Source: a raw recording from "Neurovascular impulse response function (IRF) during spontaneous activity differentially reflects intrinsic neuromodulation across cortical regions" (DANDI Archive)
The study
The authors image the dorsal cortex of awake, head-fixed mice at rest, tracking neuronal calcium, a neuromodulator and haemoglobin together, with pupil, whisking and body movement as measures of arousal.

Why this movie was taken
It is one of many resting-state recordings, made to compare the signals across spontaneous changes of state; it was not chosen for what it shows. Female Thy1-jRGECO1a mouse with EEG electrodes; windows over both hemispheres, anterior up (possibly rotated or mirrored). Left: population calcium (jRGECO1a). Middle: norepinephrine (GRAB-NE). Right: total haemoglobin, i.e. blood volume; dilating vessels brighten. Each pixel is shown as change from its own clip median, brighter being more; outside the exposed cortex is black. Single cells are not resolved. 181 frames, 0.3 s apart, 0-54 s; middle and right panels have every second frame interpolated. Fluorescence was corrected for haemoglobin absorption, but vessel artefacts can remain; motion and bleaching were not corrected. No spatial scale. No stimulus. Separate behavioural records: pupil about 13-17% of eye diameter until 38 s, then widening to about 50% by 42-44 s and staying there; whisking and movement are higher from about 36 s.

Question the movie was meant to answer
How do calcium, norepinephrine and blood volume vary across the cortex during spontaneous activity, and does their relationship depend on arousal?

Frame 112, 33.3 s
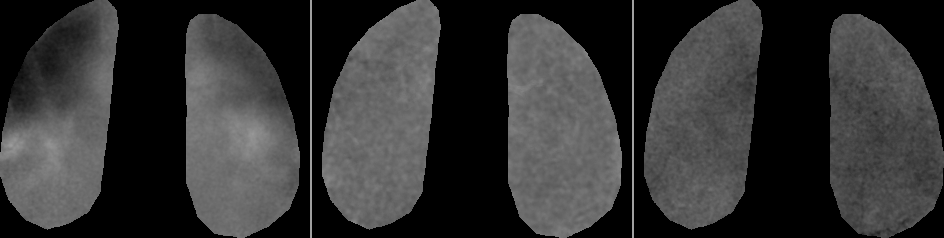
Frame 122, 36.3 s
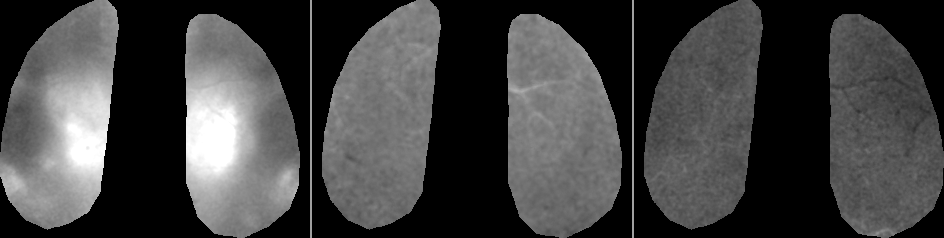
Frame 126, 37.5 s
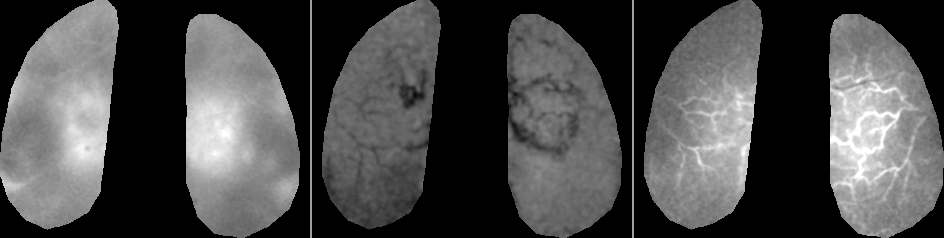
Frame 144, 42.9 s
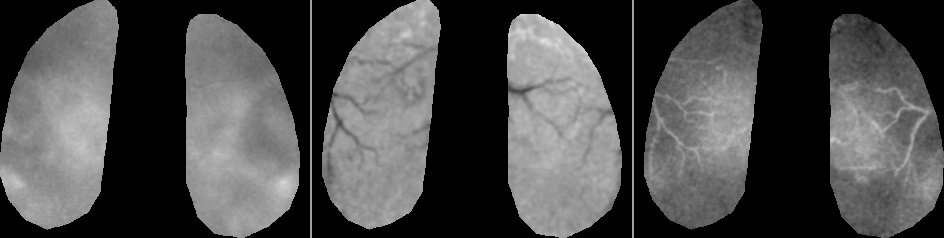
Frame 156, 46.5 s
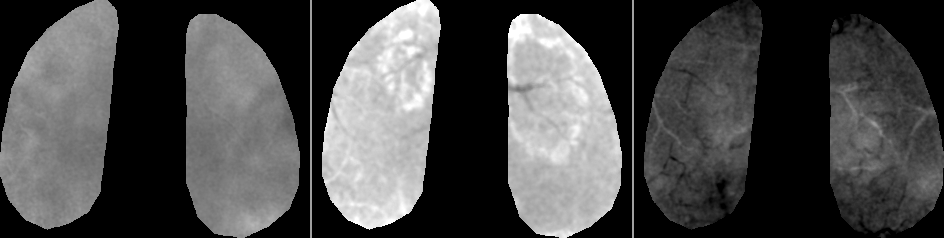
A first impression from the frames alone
Dilation appears to climb from the medial arterial loop to lateral trunks lying over quiet cortex. Seen: after the medial calcium burst, a looping arterial network near the burst centre fills first (36.9 s) while the lateral trunks are still invisible. The trunks appear by 37.5 s and reach the lateral edge strongly by 38.4 s, although lateral calcium stayed low. In GRAB-NE the same lateral vessel is absent at 36.9 s, faint at 37.5 s and thick and dark at 38.4 s. Established: arterial endothelium and muscle can conduct dilation upstream. Inference: the movie captures that spread across a whole arterial tree, on both sides, in a spontaneous event. A flow or pressure effect, or a slower systemic change with movement, could give a similar order.

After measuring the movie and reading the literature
Brain artery widening starts medially, reaches trunks later
In one mouse becoming active, surface brain arteries over the busiest midline cortex widened first and the side trunks joined to them about 0.7-1 second later, on all five branches traced; this fits known backward spread along arteries, but a weaker, slightly later rise in activity beside the trunks could also explain it.

The tests that would prove conduction along arteries could not be run here: 10 Hz data, vessel diameters, gap-junction block, many events. Two that could be run did not favour it. What follows is one event in one mouse, with a repeat in that mouse.

At about 36 s the quiet mouse began to move, and a large calcium burst lit medial cortex in both hemispheres. Within a second the looping arteries over it filled; the trunks running from the lateral edge filled later. Raw haemoglobin frames are 0.6 s apart. On 5 of 5 traced branches the medial fifths had reached 0.52-1.0 of their peak at 37.2 s and the lateral fifths 0.11-0.24. Half-rise came 0.72-1.05 s later laterally. Profiles brighten symmetrically and the image hardly shifts, so this is not motion. Saturation mainly affects right medial vessels; the left side agrees. Median subtraction and interpolation cannot create the order, though the sampling limits its precision. In movie 901, same mouse, lateral thirds were last on 4 of 4 usable branches. In four movies from other mice no repeat was confirmed.

The premise of quiet lateral cortex fails. Calcium beside the trunk ends rose 4.3-5.4% dF/F, against 5.0-8.2% medially, about 0.35-0.5 s later. A medial response kernel driven by this local calcium predicts the trunk timing almost correctly, though its size is 1.6-3.4 times too small. Flanking tissue onset also moves outward. Side-branch tips filled before their junctions on 5 of 6 traces, and trunks decayed later on 4 of 5 branches, as slow large vessels would. In 901 medial calcium did not generally fit the trunks better than local calcium.

Conduction keeps some support. The vascular delay is 1.7-2.7 times the calcium delay. On 5 of 5 branches an earlier, briefer lateral calcium peak at least as large barely moved the trunk. Early vessel change is concentrated mid-cortex, which argues against a purely systemic cause. If a pixel is about 26 um, which is inferred, the speed is about 2-3.5 mm/s, within published values.

Those values make the idea familiar. Wide-field haemoglobin imaging in awake mice has shown dilation leaving an activated site and spreading over the arterial network at about 4 mm/s, with endothelial gap junctions setting the speed (PMC12337775); retrograde pial dilation was measured before that (PMC7481125). The dataset record does not mention arterial order; the source paper could not be found.

Verdict: the sequence is seen and repeats in this mouse; its cause is untested. Upstream spread is plausible but not separated from later local firing or slow trunks. What is left as new is a spontaneous, two-sided example of a known kind.

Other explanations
1. Local coupling to weaker, later lateral calcium. For: lateral calcium rose and its timing nearly suffices in the main event; flanking tissue onset also moves outward. Against: earlier brief lateral peaks barely moved the trunks on 5 of 5 branches, predicted amplitude too low, and in 901 its prediction is early (16.0-16.9 s against 17.4-18.3 s), though those kernels are poorly constrained. About 40% as main cause.
2. Slower kinetics of large trunks. For: trunks decay later on 4 of 5 branches; thin side-branch tips fill before the trunk on 5 of 6; in 901 a slower kernel on local calcium fits (r2 0.87-0.98). Against: in the main event the fitted lateral time constants (0.2-0.5 s) are not consistently longer than the medial ones (0.1-0.6 s). No diameters. About 30% as an important part.
3. Flow, pressure or systemic effect of movement and arousal. For: movement and pupil change at this time; trunks stay filled. Against: early vessel change is concentrated mid-cortex (99th percentile 37-44, against 14-18 frontally and 22-27 posteriorly). About 20% for the early order, higher for the late plateau.
4. Processing: interpolation, saturation, motion, excerpting. Under 5% as the source. Subtracting each pixel's fixed median cannot change timing; 0.6 s sampling limits precision but not the medial-first order seen in one raw frame (37.2 s). Branches were traced on this event's own images, which selects vessels that dilate but does not favour an order.
Probabilities overlap because causes can act together.

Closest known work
Nearest opened: PMC12337775: awake mice, wide-field total haemoglobin with neuronal calcium; dilation first appears near the activated cortex, then spreads over large stretches of the arterial network at about 4 mm/s, slowed to about 1.5 mm/s without arterial endothelial Cx37/Cx40. Same: signal, scale, order. Differs: focal visual or optogenetic stimulation, many repeats, causal test. What is left as new here: only an unstimulated, two-hemisphere, arousal-linked example in one mouse, without a causal test.
PMC7481125 (opened): retrograde pial dilation in awake mice, 1.15 mm/s by diameter and about 1.6 mm/s by total haemoglobin. Stimulus-evoked, short segments.
PMC8270975 (opened): in awake cortex, onset order across vessel compartments is highly variable; a caution.
PMC12361817 (opened): resting vasomotion in awake mice; cites Munting 2023 (PMC10581232), titled 'Spontaneous vasomotion propagates along pial arterioles in the awake mouse brain like stimulus-evoked vascular reactivity', and Broggini 2024 (PMC11257831). Both were tried and are not in the open collection, so known by title and citation only; they may narrow the novelty further.
PMC6286957 and PMC7935492: abstracts only, gap junctions and capillary-to-arteriole retrograde signals.

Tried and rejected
- Interpolated frames as the cause of the order: rejected.
- Saturation: affects right medial cores mainly; left branches agree.
- Motion: rejected for 37.2-39.6 s.
- Linear filters trained on quiet time (before 35 s): predicted almost no burst response from local or medial calcium, so uninformative.
- Quiet-time cross-correlation of medial and lateral vessel signal: main movie zero lag on 3 of 5 branches (right), 0.6 s later laterally on 2 (left); inconsistent in 901. No steady spread outside the large events at 0.6 s sampling.
- Side-branch test: tips led their junctions on 5 of 6 traces, against spread by path length from the trunk; several traces were short, faint or included trunk, and two (R3, L3) are not lateral side branches off a trunk.
- Posterior right branch has a detour with weak contrast near 84-113 px, where early filling is out of order (0.47 against 0.32 just medial to it); the end-to-end order does not depend on it.
- Not run: measured onset in the other mice, 10 Hz data, diameters, any intervention.

